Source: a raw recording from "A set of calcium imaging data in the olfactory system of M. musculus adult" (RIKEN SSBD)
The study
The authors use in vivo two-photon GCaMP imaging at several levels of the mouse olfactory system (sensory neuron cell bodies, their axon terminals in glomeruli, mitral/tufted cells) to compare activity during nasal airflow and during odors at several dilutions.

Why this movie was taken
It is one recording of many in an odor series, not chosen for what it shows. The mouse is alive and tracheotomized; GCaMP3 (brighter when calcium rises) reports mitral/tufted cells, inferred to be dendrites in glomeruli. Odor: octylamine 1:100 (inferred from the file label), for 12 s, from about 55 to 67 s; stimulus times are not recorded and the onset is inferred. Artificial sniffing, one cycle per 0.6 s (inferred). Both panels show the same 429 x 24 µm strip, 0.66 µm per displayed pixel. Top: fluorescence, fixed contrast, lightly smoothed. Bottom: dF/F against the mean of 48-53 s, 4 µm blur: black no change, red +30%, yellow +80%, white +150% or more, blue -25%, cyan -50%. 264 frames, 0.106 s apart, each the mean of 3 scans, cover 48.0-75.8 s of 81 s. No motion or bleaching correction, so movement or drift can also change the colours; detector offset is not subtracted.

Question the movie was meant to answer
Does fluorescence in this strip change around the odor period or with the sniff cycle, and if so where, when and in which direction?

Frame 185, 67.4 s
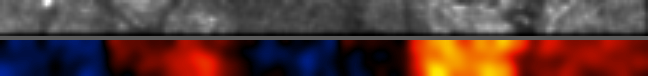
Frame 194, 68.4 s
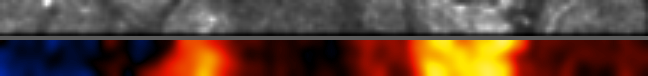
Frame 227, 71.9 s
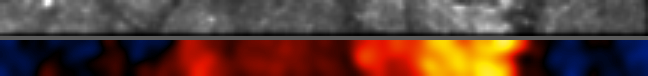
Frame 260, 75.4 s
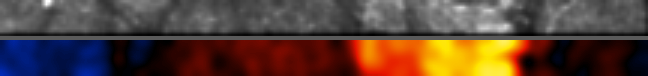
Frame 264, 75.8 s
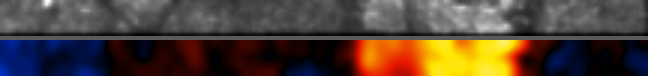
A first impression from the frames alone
A strongly driven glomerulus changes from sniff-gated bursts to bright, almost unmodulated calcium after the inferred odor end, and keeps climbing. Seen: during odor, GCaMP3 in this territory swings by about 25% every sniff around +55%. After a last burst at 68.4 s it settles near +56 to +60%, then climbs to +75 to +79% by 75.8 s with only small swings. The unfiltered fluorescence is visibly bright too, so this is not a display effect, and bleaching would act in the opposite direction. Simple GCaMP3 saturation is unlikely, because at +55 to +70% during odor the same dendrites still swung fully. Slow indicator decay cannot give a rise lasting over 8 s. The middle keeps its airflow rhythm, so airflow has not stopped. Established: sensory input is normally gated by inhalation, and amines carry charge at mucus pH. Inference: either octylamine retained in mucus keeps sensitive receptors tonically active, or the glomerular network (dendritic glutamate, external tufted cells) holds itself in an up-state. Amine-sensitive (TAAR-like) receptors are a guess.

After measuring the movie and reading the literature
Smell response outlasts odor and loses sniff rhythm
In four of four recordings of one imaging field, a patch of mouse smell-brain dendrites that pulsed with every sniff during a 12-second amine odor stayed bright after the inferred end of the odor, rose for about five seconds, nearly stopped pulsing, and then pulsed weakly at a shifted time in the sniff; the cause is untested.

First, what is missing. No blank-air trial, other dilution, sensory-terminal recording or odor measurement is available, so the cause is untested. The odor end at 67 s is itself inferred, although several territories change there together.

What is seen: one territory of presumed mitral/tufted dendrites, in one field, in 4 of 4 repeats. During odor it pulses at the sniff rate (amplitude about 16-17%) around a raised mean. Large pulses last about 1.5 s past 67 s. Then the rhythm nearly vanishes (0.6% in the main movie, 69-72 s) while mean calcium stays high and rises above both odor means. The rise stops by about 73-74 s in 4 of 4, and one movie then declines, so the first reader's continued climb needs narrowing.

At matched brightness, swings after odor are about three to five times smaller where both sides have enough windows, so indicator saturation is not a sufficient cause. Lateral shift is at most 0.33 um, and F's fine-structure contrast is stable between odor and late. Against that, texture has moved somewhat from baseline and the dark gap brightens, so a small focus change and spread light are not excluded. They would not explain why A and G dim.

The late rhythm is more than a remnant. It is shifted by 130-192 degrees in 4 of 4, with bootstrap intervals excluding zero; the same measure finds 0-9 degrees in A and 2-19 in G. It is faint and, early in that period, near noise in two movies.

Preferred reading, about 45%: lingering, falling octylamine drives this glomerulus tonically while inhibition lifts. Staggered courses in C, D and E fit. E's onset blip, which would add support, is clear in the whole region in only two movies. Persistent firing held within the bulb (30%) and continued delivery (12%) remain open. Receptor type is a guess.

The nearest opened paper, PMC8059884, already describes tonic, respiration-uncoupled and slowly ending glutamate input; PMC6397951 describes glomerular calcium peaking long after offset. Two papers on persistent mitral discharge and odor afterimages, known here only by title, and the probable source, on odor-induced phase shifts, were not opened. What is left as new is the sequence in one glomerulus: pulsed, then tonic, then phase-shifted. Averaging three scans or the dF/F display could not create it, because odor and late frames are treated alike. I score it a modest new case of a known kind.

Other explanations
1. Persistent firing held by cells or network after sensory input ends: about 30%. For: G stops and undershoots while airflow rhythm returns in D; published precedent. Against: E begins only after odor and C has its own course, so a mechanism confined to F is not enough.
2. Odor still delivered after 67 s: about 12%. Against: G collapses within about 1.5 s in 4 of 4. Slow washout of the line is not excluded and merges with the preferred reading.
3. GCaMP3 compression as sole cause of the lost rhythm: about 4%. Against: level-matched swings. For a contribution: after 72 s F sits near the crest of its odor pulses. It cannot by itself explain the rise.
4. Axial focus drift, motion or bleaching: about 4%. Against: F's fine-structure contrast is unchanged between odor and late (0.064/0.065, 0.085/0.086, 0.079/0.077, 0.093/0.091) and odor-late texture correlation is 0.95-0.97 in 4 of 4. For: baseline-late correlation in F is lower (0.83-0.90) than baseline-odor (0.91-0.94), and the gap's late correlation is only 0.50-0.79. No structural channel exists.
5. Light from neighbours: about 5% for the late gain. The dark gap rises about 25-39% and the dark edge at x 405-412 about 40-55%, so spread light is present; but E is smaller than F, and E shows no comparable phase shift.

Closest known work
Nearest opened: PMC8059884 (passages). Same: tonic, respiration-uncoupled glutamate rises on mitral/tufted dendrites, and prolonged increases returning slowly after offset, differing between glomeruli. Left as new: the same glomerulus going from strong sniff pulses in odor to a brighter, nearly unmodulated state after it, then a phase-shifted weak rhythm. It cites Matsumoto 2009 'Odor-induced persistent discharge of mitral cells in the mouse olfactory bulb' and Patterson 2013 'odor afterimage'; neither was opened and either may already contain the persistence.
PMC6397951 (passages). Same: glomerular juxtaglomerular calcium prolonged after odor or peaking long after offset. Differs: other cells, no rhythm change in the passages read.
PMC3578271 (passages): offset responses in 2% of glomerular regions; resembles C more than F.
PMC6597857 (passages): mitral excitation outlasting sensory input after one inhalation; inhalation-linked suppression.
PMC7073388 (passages): GCaMP3 in TAAR glomeruli with amines, 2 s pulses; no such persistence in the passages read.
PMC3610170 (passages): apparent offset responses from sniff bursts; here D keeps about 1.67 Hz.
PMC6397952, PMC5890244, PMC6056506, PMC8085013, PMC11908152 (passages): nothing closer in those passages.

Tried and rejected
Repeated frames: none. Lateral motion: at most 0.33 um. Clipping: negligible. Saturation as sole cause: rejected by level matching. Mixture of G and E: R2 0.63-0.72 with E weights of 1.4-1.8 in the movies printed. Airflow stop: rejected, D and A keep their rhythm. Noise: off-frequency control and cycle bootstrap, with A and G as positive controls. Processing: averaging three scans (0.106 s per frame) hardly attenuates a 0.6 s rhythm and treats odor and late frames alike; the strip is one thin plane, not a projection; the baseline choice scales the level but cannot make a change within F over time, and undoing gamma does not create it. Smoothing and spread light can blur borders. The excerpt ends at 75.8 of 81 s, so final recovery is unseen.
Measurements against the reading: plateau or decline after about 73-74 s, weak phase signal at 71-73.4 s in two movies, lower baseline-late texture correlation, brightening gap, marginal E onset blip. Not run, no data: blank air, dilutions, sensory terminals, odor sensor.

